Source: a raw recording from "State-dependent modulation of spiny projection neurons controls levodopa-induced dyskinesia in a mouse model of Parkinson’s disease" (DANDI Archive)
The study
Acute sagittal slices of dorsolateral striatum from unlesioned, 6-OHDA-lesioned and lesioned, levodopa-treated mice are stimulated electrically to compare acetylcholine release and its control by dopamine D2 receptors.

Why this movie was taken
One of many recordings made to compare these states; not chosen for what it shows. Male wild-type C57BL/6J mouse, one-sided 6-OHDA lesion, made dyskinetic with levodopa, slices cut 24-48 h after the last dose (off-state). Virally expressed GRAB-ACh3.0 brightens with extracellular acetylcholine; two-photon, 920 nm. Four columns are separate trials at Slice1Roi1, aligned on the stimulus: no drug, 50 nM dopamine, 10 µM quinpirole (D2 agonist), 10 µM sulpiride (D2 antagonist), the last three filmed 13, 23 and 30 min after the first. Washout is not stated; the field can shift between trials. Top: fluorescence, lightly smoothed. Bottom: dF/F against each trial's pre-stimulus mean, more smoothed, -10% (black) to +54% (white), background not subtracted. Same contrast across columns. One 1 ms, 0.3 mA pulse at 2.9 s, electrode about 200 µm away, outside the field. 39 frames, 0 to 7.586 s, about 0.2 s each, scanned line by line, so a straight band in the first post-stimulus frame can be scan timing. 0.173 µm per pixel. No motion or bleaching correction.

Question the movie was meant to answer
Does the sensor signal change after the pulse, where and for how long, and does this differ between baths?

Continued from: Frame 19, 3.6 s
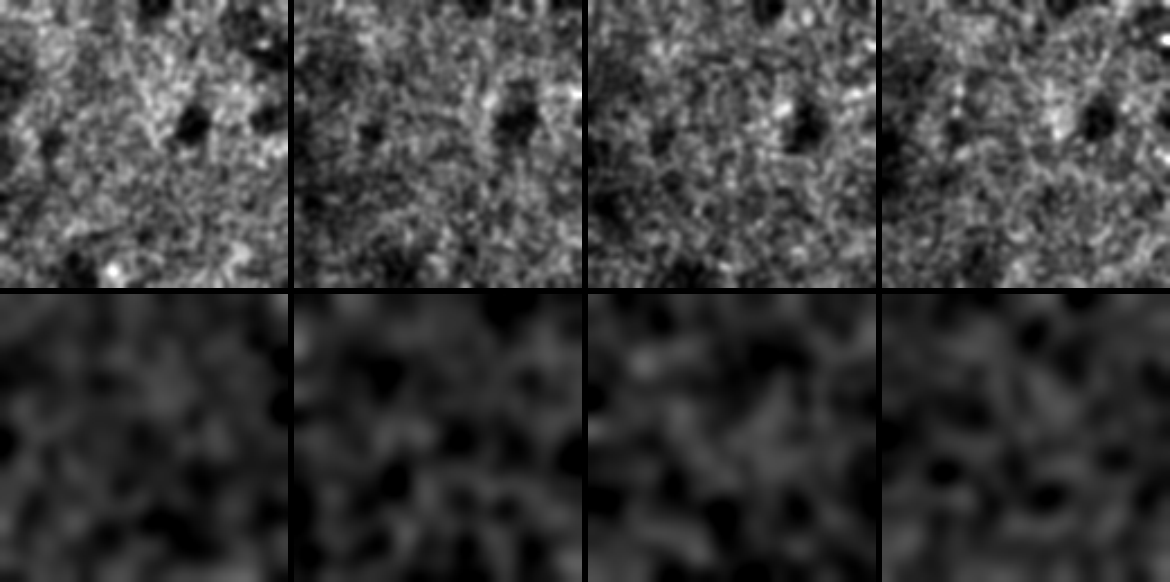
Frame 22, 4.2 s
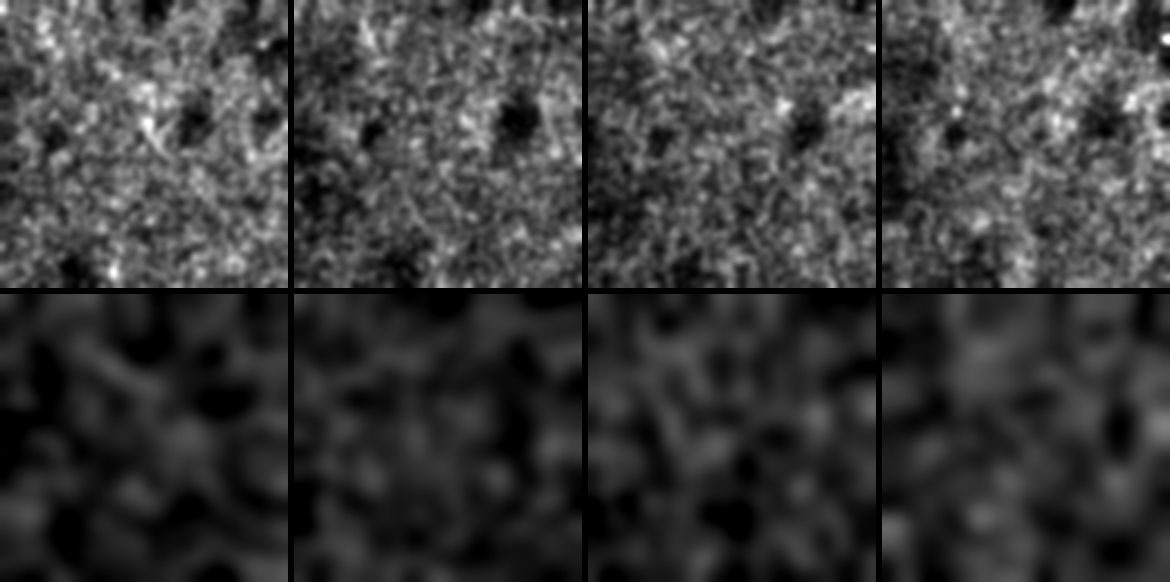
The cholinergic axons show no second release of the evoked kind up to 1.3 s after the pulse, but sulpiride neuropil brightens slightly as a whole at 4.2 s. Its field average rises to about 4% above the pre-pulse level, from 1% at 4.0 s, in every part of the field; that is roughly a ninth of the evoked peak and well outside the frame-to-frame scatter. Small spontaneous releases from several axons, freed from D2 inhibition, could do this, but so could a slight focus change, since a dip persists near the main dark profile, whose outline has blurred. The other baths move by 1 to 2% at most, including quinpirole's fainter, mostly transient rise at 4.0 s.

Without drug, a thin bright process sharpens beside the main dark profile without a matching broad dF/F rise, which suggests refocusing rather than release. Dopamine neuropil remains within flicker. The suppressed baths show no late, coordinated release, further support for D2 receptors reducing release rather than delaying it.

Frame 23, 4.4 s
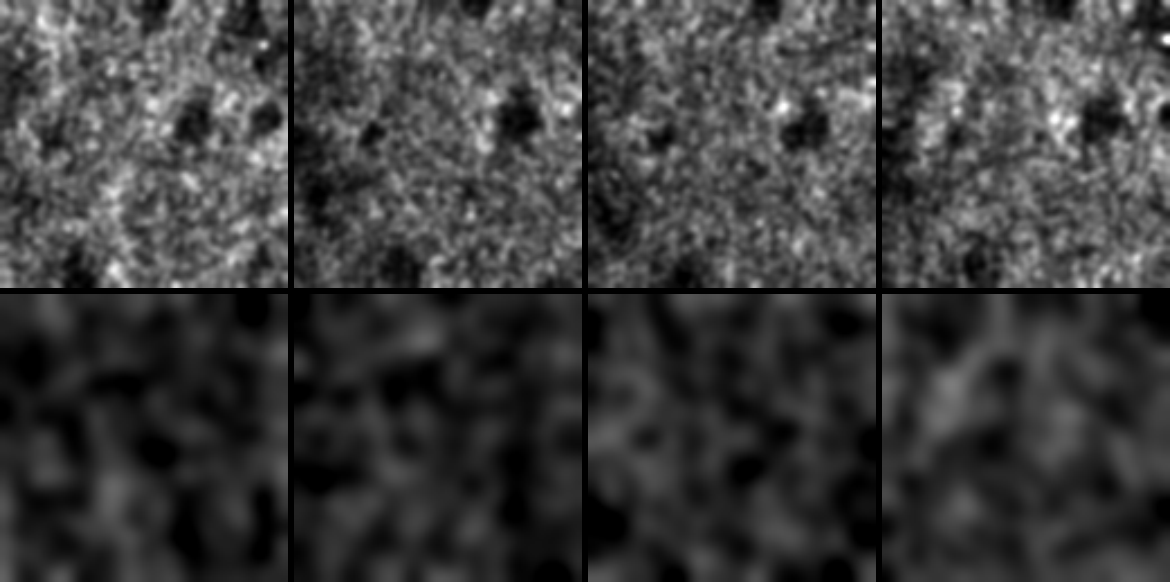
Sulpiride neuropil stays brighter than before the pulse, so its rise at 4.2 s was not a single-frame flicker. The field average is now nearly 5% up, about an eighth of the evoked peak, while the other three baths stay within 2% of rest. The evoked signal lost two-thirds of its rise in 0.2 s, so one small release at 4.2 s should have faded; holding this level needs release spread over several frames, perhaps from a few axons firing out of step, or a slow optical change. The brightest patches have regrouped beside the small dark profile and between it and the main one, which both would allow. The main profile has sharpened while the small one has blurred, so a refocus cannot be excluded.

Without drug, the thin bright process of 4.2 s has faded with no spreading dF/F change, supporting refocusing there. D2 blockade shows no convincing second burst, only this weak, sustained lift of unsettled origin.

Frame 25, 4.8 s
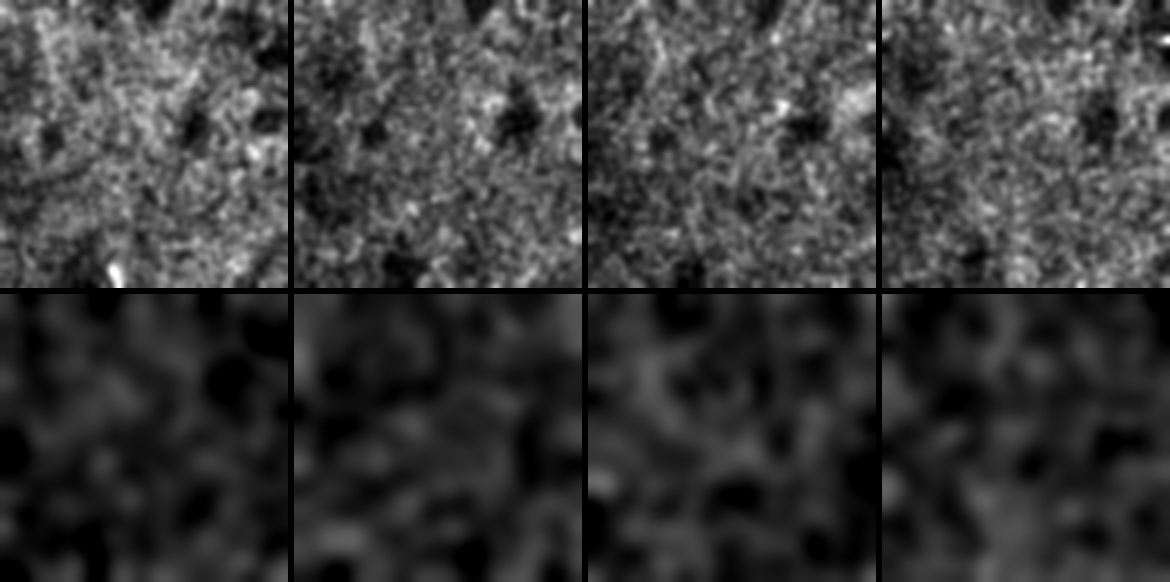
The cholinergic axons still show no second burst by 4.8 s, about 1.9 s after the pulse, and sulpiride's weak lift is subsiding slowly. Its field average is about 3% above the pre-pulse level at 4.6 s and 2% at 4.8 s, while the weak brightening beside the small dark profile shifts and regroups. A single release would have cleared several times faster, so either scattered small releases from a few axons continue or the focus is drifting; one trial cannot tell these apart. D2 blockade has not visibly made the axons fire together again.

Without drug, a short bright process appears beside a dark profile at the field's edge with no matching dF/F rise, probably a structure coming into focus. Dopamine and quinpirole neuropil gain only weak, separate patches, so nothing suggests that the suppressed release is arriving late.

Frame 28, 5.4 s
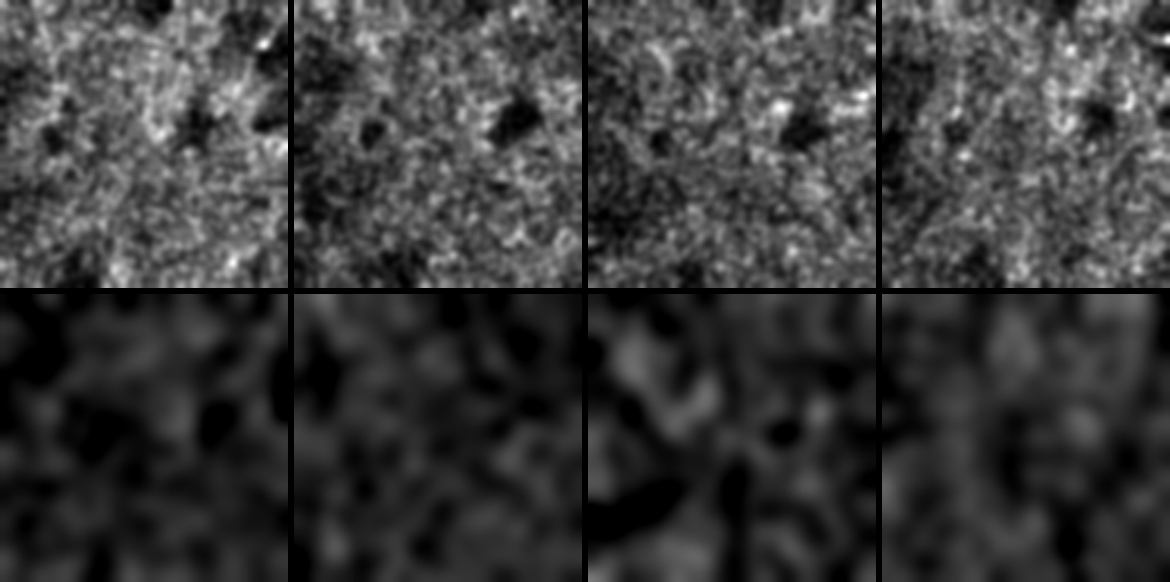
The cholinergic axons still show no second burst 2.5 s after the pulse. Sulpiride neuropil nevertheless holds an average 2 to 3% above its pre-pulse level from 5.0 to 5.4 s, a small lift that the other baths lack, while its brighter patches change place, from a streak at 5.2 s to separate patches at 5.4 s. Unsynchronised release under D2 blockade or slow optical drift could each sustain it.

Quinpirole shows the strongest local change: at 5.4 s a curved patch brightens while the dip over the dim margin deepens. Released acetylcholine should not darken neighbouring neuropil, D2 activation had suppressed the evoked response, and the tissue there is briefly distorted relative to its earlier frames, so a small shift fits better than late release. A small local release within the bright patch cannot be excluded from one frame. Without drug, the short bright process at the field's edge vanishes, returns and fades again, which supports refocusing. Dopamine neuropil remains within flicker.

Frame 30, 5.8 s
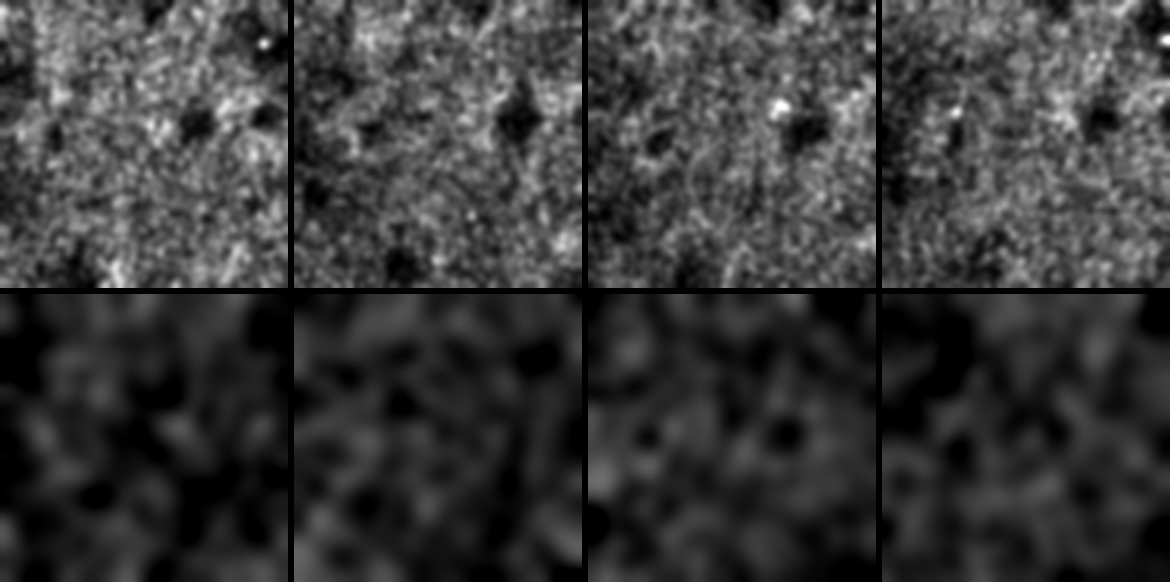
The cholinergic axons show no coordinated second release up to 2.9 s after the pulse, and acetylcholine is back near rest in every bath. Sulpiride's weak lift ends by 5.6 s, having lasted about 1.4 s. That is far longer than clearance of one release, so it was either a run of small, unsynchronised releases or an optical drift that reversed; neither is established.

The quinpirole patch of 5.4 s outlasts ordinary flicker: it is still bright but reshaped at 5.6 s, with a new bright area at the neuropil's edge, and has largely subsided by 5.8 s. That duration alone could suit a small local release, since the evoked signal also took a few frames to clear. However, the deep dip over the dim margin shrinks as the patch fades, and the tissue there regains its earlier match, so a brief shift explains both better than acetylcholine does. Dopamine's small central patch at 5.6 s is gone by 5.8 s. D2 activation shows no convincing delayed release.

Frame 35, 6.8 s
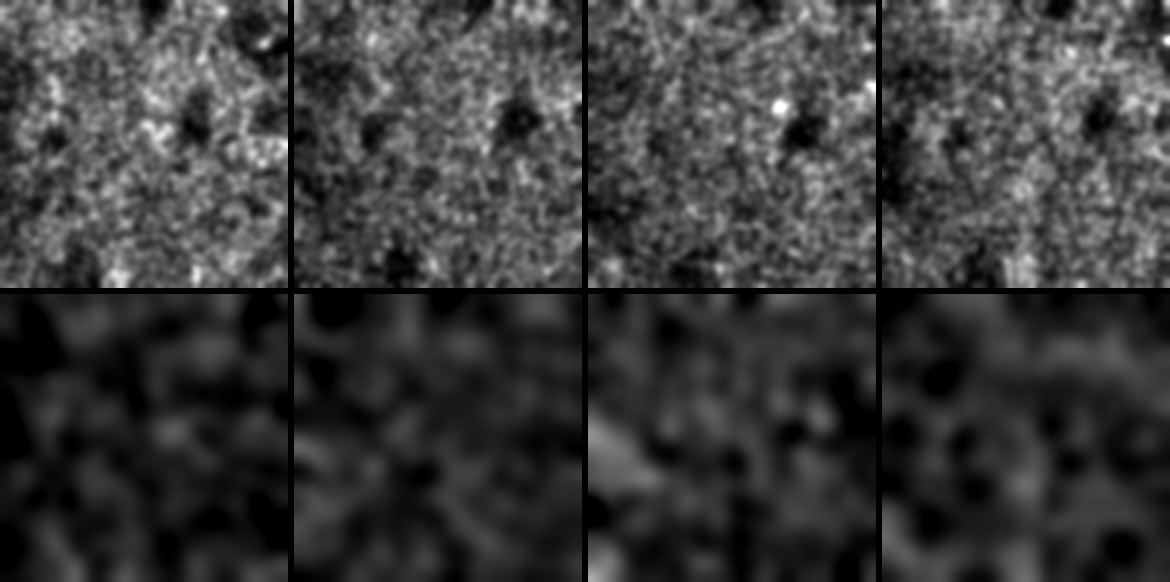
The cholinergic axons show no coordinated second release up to 3.9 s after the pulse, and acetylcholine stays near rest without drug and under dopamine and quinpirole. Quinpirole makes the most conspicuous change: a wedge over the dim margin stands out at 6.8 s. Weaker patches appeared along that margin at 6.0 and 6.6 s, with little there at 6.4 s, so this is not one release decaying. The baseline there is low, so a slight shift or a few extra photons inflate dF/F, and the average over the neuropil rises by less than 2%. This field has also drifted by a few tenths of a micrometre since before the pulse. A small local release that escapes the D2 brake remains possible, but one frame cannot establish it.

Under sulpiride, the field average is again 2 to 3% above its pre-pulse level at 6.0 to 6.2 s, weaker than at 4.4 s, while patches move from the field's edge to beside the main dark profile, then elsewhere, without decaying in place. D2 blockade thus still gives no convincing recurrent burst. Without drug, a dark profile sharpens and blurs, consistent with continuing small focus changes.

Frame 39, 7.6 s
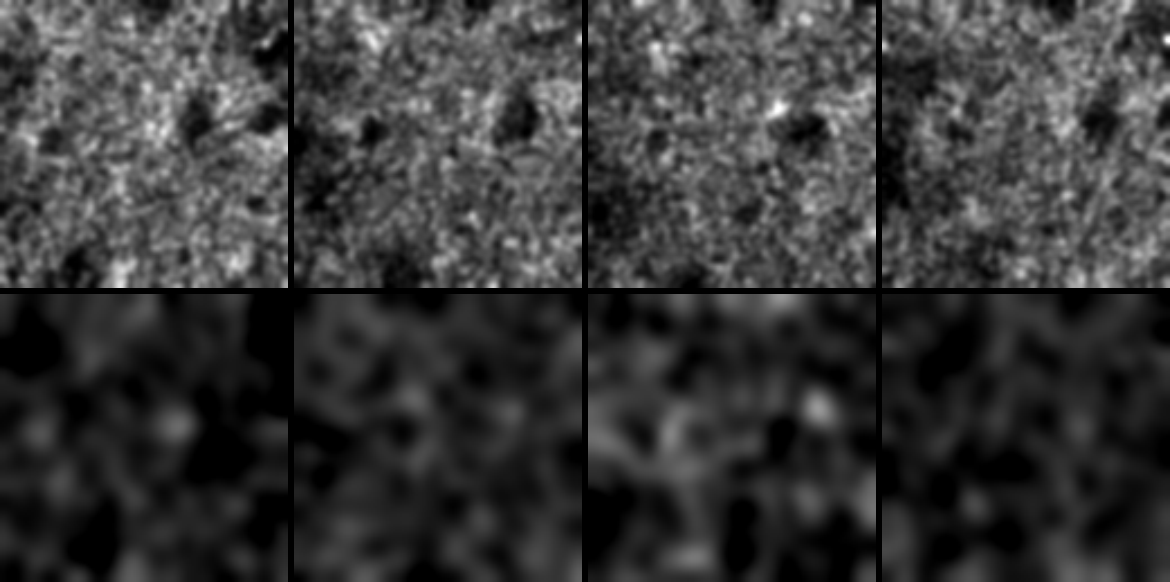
The cholinergic axons end the recording without a second coordinated release, 4.7 s after the pulse, and acetylcholine appears near rest in every bath. Quinpirole's wedge over the dim margin breaks up by 7.0 s, but a small bright spot beside the main dark profile holds its place and strengthens to the end. The evoked signal lost two-thirds of its rise in 0.2 s, so one release could not last this long. Bright and dark patches flank opposite sides of the profile, as expected from the slow drift of this field, about 0.3 to 0.4 µm from its baseline position. No-drug neuropil keeps a weaker spot and dip around its own main profile. Continuous local release is unlikely but not excluded.

Overall, one pulse released acetylcholine widely for about half a second. Dopamine cut the response to about a third and quinpirole to a trace at most, so D2 control survives lesion and levodopa here. Sulpiride's slightly larger peak cannot by itself show residual D2 tone, because each bath has a single sequential trial.

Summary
Cholinergic interneuron axons supply acetylcholine to this striatal neuropil, dopamine D2 receptors can restrain its release, and acetylcholinesterase is expected to clear it. From 0 to 2.8 s, GRAB-ACh3.0 shows no coordinated release in any bath: all four dim together by several percent over the first 0.6 to 1 s, probably from illumination, and then flicker. Under sulpiride, two local patches at 0.8 and 1.0 s each fade to about a quarter within 0.2 s; they could be spontaneous release or tissue movement. After the pulse at 2.9 s, the axons release acetylcholine together: at 3.0 s the sensor rises about 30% without drug, 36% under sulpiride, 10% with dopamine and at most 2 to 3% with quinpirole, probably because D2 receptors reduce calcium entry and release at the terminals. The signal then falls with a time constant near 0.15 s, to a third by 3.2 s and near rest by 3.4 to 3.6 s. No second burst follows before 7.6 s, but sulpiride neuropil is weakly brighter as a whole, 2 to 5%, from 4.2 to 5.4 s. Quinpirole's late patches fit drift of that field better than release.

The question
The movie answers this largely, for one trial per bath. The signal clearly changes after the pulse without drug, under sulpiride and, at about a third of the size, with dopamine. The rise covers the neuropil and is weaker in dark profiles. The unresponsive strip along one edge at 3.0 s and the gradient beside it come from scan timing: that strip was read before the release, and it is raised like the rest at 3.2 s. Dopamine's response has the same time course as the no-drug one, so D2 activation scales release rather than delaying it, and quinpirole nearly abolishes it. Sulpiride's recovery argues against simple rundown. Whether sulpiride truly exceeds no drug is unresolved: its excess is a fifth in dF/F but a tenth in added brightness, washout is unstated, and in recordings from two other dyskinetic mice sulpiride's response was smaller than the no-drug one, at about 0.6 of it.

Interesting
First, only 50 nM dopamine removes about two-thirds of the response. The suppression is convincing, and recordings from two other dyskinetic mice (about a quarter to a third left) and two lesioned, untreated mice (about a fifth to over a quarter left) look alike. Sensitised terminals or loss of dopamine uptake could explain it, but levodopa is not clearly needed. Dose-response curves for dopamine and quinpirole in unlesioned and lesioned slices, with uptake blocked, would separate these.

Second, D2 blockade barely raises evoked release here, whereas in one unlesioned slice sulpiride raised a small no-drug response more than threefold. Loss of dopamine axons may have removed the tone that sulpiride would lift. Confidence is low to moderate, with so few recordings and fixed drug order. Randomised order, dopamine depletion of control slices and repeated pulses would test it.

Third, the brief patches at 0.8 to 1.0 s and the weak lift from 4.2 to 5.4 s both occur under sulpiride, and the patches fade as fast as the evoked signal. They might be spontaneous, partly unsynchronised release. Confidence is low, since movement or focus drift could mimic both. Longer sulpiride recordings with motion correction, with and without tetrodotoxin or a muscarinic antagonist that silences the sensor, would decide.

